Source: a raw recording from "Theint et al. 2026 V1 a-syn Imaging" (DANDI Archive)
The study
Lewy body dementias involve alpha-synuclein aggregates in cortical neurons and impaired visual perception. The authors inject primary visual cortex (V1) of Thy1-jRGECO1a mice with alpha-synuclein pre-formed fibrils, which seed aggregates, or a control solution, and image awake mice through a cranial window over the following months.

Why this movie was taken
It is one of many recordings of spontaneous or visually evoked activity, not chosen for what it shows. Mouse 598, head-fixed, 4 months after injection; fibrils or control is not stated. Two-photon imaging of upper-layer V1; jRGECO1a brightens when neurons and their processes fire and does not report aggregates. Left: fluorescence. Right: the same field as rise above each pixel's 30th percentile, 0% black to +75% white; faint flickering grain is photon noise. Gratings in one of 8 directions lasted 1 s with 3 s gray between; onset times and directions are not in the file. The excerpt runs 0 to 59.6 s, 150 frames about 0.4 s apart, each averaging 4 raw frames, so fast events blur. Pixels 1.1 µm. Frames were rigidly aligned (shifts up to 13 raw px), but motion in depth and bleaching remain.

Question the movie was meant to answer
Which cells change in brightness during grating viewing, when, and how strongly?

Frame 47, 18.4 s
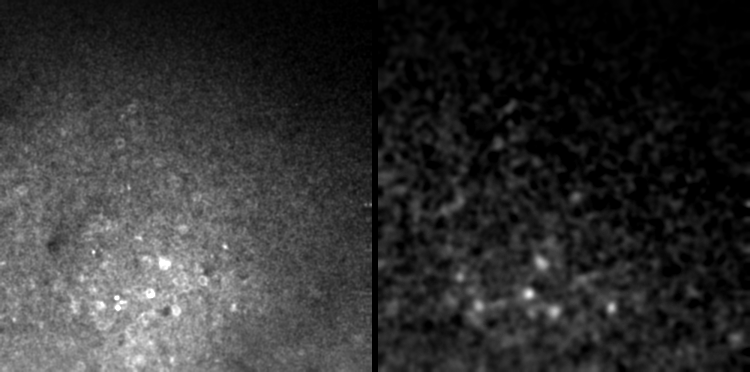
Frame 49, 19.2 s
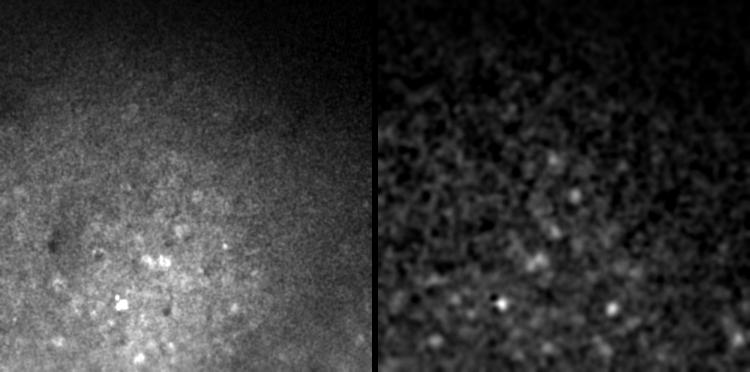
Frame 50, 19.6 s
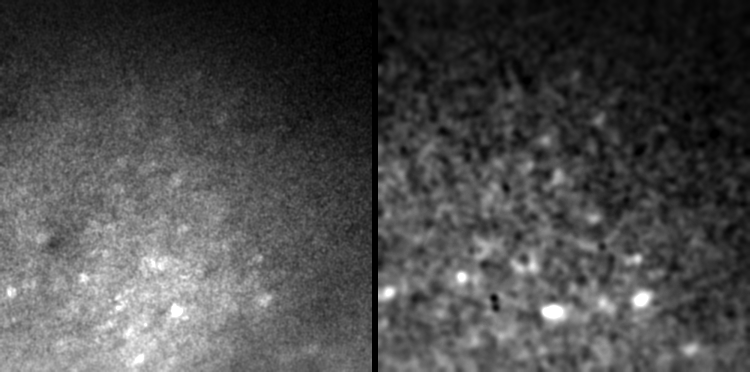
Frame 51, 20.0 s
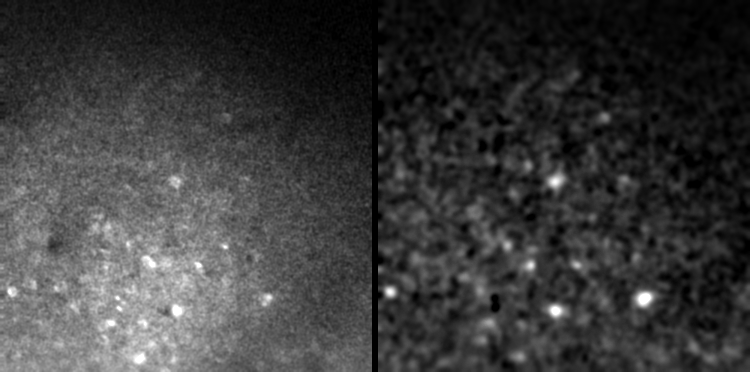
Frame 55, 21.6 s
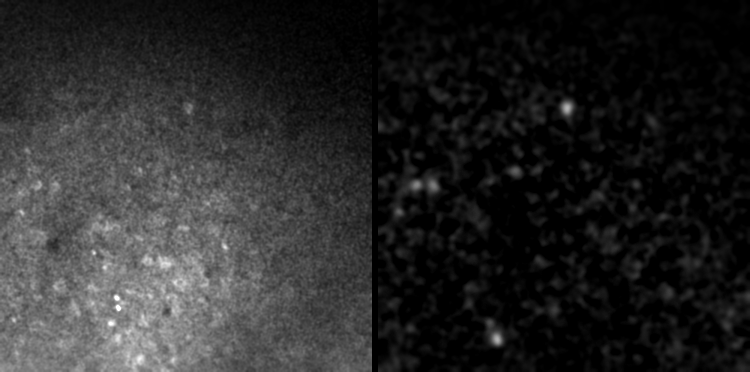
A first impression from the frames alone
The same four cells light up in two off-grating shared rises about 31 s apart. Seen: comparing 18.4 and 49.2 s, four bright cells fall at matching places relative to the gap and to each other: one high above the gap, one just above it, one on its edge and one to its right. Each frame also has a leftward cell that does not match. Notes 8 and 19 treated these frames separately. Neither rise follows the screen glow by the usual 0.4 s. Inference: a local group of pyramidal cells may be recruited together in spontaneous or arousal-linked events, with a membership different from the cells active at gratings. The main rival is that both frames sample the same displaced depth. The landmark dots were smeared at 18.4 s but judged sharp at 49.2 s, which weakens that rival without removing it.

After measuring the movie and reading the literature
Same four cells flash together twice between gratings
Four nearby neurons in mouse visual cortex brightened together twice, 31 seconds apart and outside the usual moments of screen response, but two repeats found after searching are about what chance could give, so they do not show that the cells work as a group.

Small groups of cortical pyramidal cells often fire together between stimuli in waking mice. Here the question was whether four cells near a vessel-like gap did so twice as a unit, or merely came into view or coincided.

The sighting holds: 4 of 4 cells are bright in frames 47 and 124, and in none of the other 148. The events fall 2.8 s and 1.6 s after the 4.0 s screen glow, away from the main response but not at one phase. The above-gap cell, and more weakly the high cell, leads by one frame in both. With four raw frames averaged, 'together' means within about 0.4 s.

The evidence that they form a group is weak. Shifting the four traces alone gives p about 0.0001, but these cells were picked because they matched. When every off-beat frame pair is searched in shuffles that keep cell and frame totals, six settings give p from 0.03 to 1.0, and only 1 of 6 is below 0.05, with hand-placed cells. Chance remains the single most likely account of the repeat, though not proven.

A depth shift is not sufficient on the evidence available, but is not eliminated. Of 26 frames closest in background structure, none has more than two of the four cells active, and removing structure and brightness leaves all four at z 3.8-7.5 in both frames. Against my reading, the two frames are structurally closer than 89% of pairs, a component jumps at frame 124, movement blur starts right after the first event, and field brightness falls to its lowest after the second. No z-stack exists here. The reporter's half-decay of 110-180 ms makes single-frame flashes plausible as activity.

The claim of separate membership is too strong. The edge cell has 14 of 24 active frames, and the right cell 6 of 9, within 1.2 s of the glow; the high and above-gap cells have 0 of 5 and 1 of 6. None shows a significant phase preference.

Recurrence of co-active sets is clear in this movie and in 1 of 5 others, mouse 271, mostly on the beat there; mouse 909 with gratings is borderline, and the three spontaneous movies show none. The four cells themselves cannot be tested elsewhere.

Recurring ensembles in awake V1 are already described (PMC8376248), leaving only one more example. The source preprint could not be read, and this mouse's treatment is unknown. Cause, whether arousal, offset response or local wiring, is untested; the full recording with stimulus and pupil logs would be needed.

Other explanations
1. Chance overlap selected after viewing, about 48%. For: 5 of 6 search-corrected settings non-significant; 2 events only. Against: pair ranks 3-30 of 3,570 off-beat pairs, and all-four matches occur nowhere else.
2. Movement or arousal recruiting the cells, about 20%, inferred. For: strong blur and structural change start at frame 48, one frame after the first event; after the second, whole-field brightness falls from +0.9 to -2.2 SD by 50.0 s, the lowest level of the clip. Against: no behaviour data; structure at the second event is ordinary.
3. Same displaced depth, about 12% as main cause. For: the two frames are structurally closer than 89% of frame pairs; excluding active cells, frame 124 is among the nearest to 47 (though differences are within noise); dots a little dim in both; a structural component jumps from -13 to +16 (sd 21) at frames 123 to 124; brightness dips beside both events. Structure and brightness explain 18-68% of the traces outside the events. Against: look-alike frames and residuals above.
4. Grating offset, late or direction-specific response, about 12%. For: 49.2 s is near a presumed offset; edge and right cells are often active after the glow. Against: different phase at 18.4 s. Stimulus log missing.
5. Stimulus-independent local ensemble, about 8%. Allowed, not shown.
6. Synuclein effect: untestable, treatment not stated.

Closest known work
Nearest, opened in passages: PMC8376248. Awake mouse V1 layer 2/3; co-active ensembles recur in spontaneous and grating sessions, and cells tuned to inter-stimulus periods or locomotion are shown. Same: recurring co-active pyramidal cells within and outside stimuli. Differs: many events in 5-minute sessions, three planes, GCaMP. Nothing is left as new here except this example, in a mouse of unknown treatment.
PMC9534770 (opened in passages): awake auditory cortex, population events of about 330 ms between sounds forming reproducible assemblies distinct from evoked ones. Differs in area; here two of four cells are often active after the glow.
PMC8643497 (opened in passages): striatal fibrils raise whisking-linked pairwise correlation in S1. Differs: area, injection site, group comparison.
PMC6181368 (opened in passages): reporter decay only.
PMC7318612 (not opened): z-motion artefacts and correction.

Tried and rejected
A check masked the target cells as static dots; a check still missed two; both discarded. In a check the ROI for the high cell fell on its silent neighbour; replaced by a check. Gap and large-vessel contrast as depth measures were too noisy. The raw-correlation look-alike test was weak because correlations differ by only about 0.005, so components were used; these do detect the visible disturbance at frames 48-50 (z -3.8 to -6.4). Lateral shifts were removed before delivery and cannot be read. My first statement that no disturbance accompanies the second event was too strong: brightness falls sharply after it.
Could processing have made it? Averaging 4 raw frames can merge successive firing into one frame, so 'together' means within about 0.4 s. Rigid alignment leaves depth motion. The right panel's baseline cannot be the cause, since the rises are in the left panel. The 60 s excerpt, 600 of 1,500 raw frames, limits the count to two.

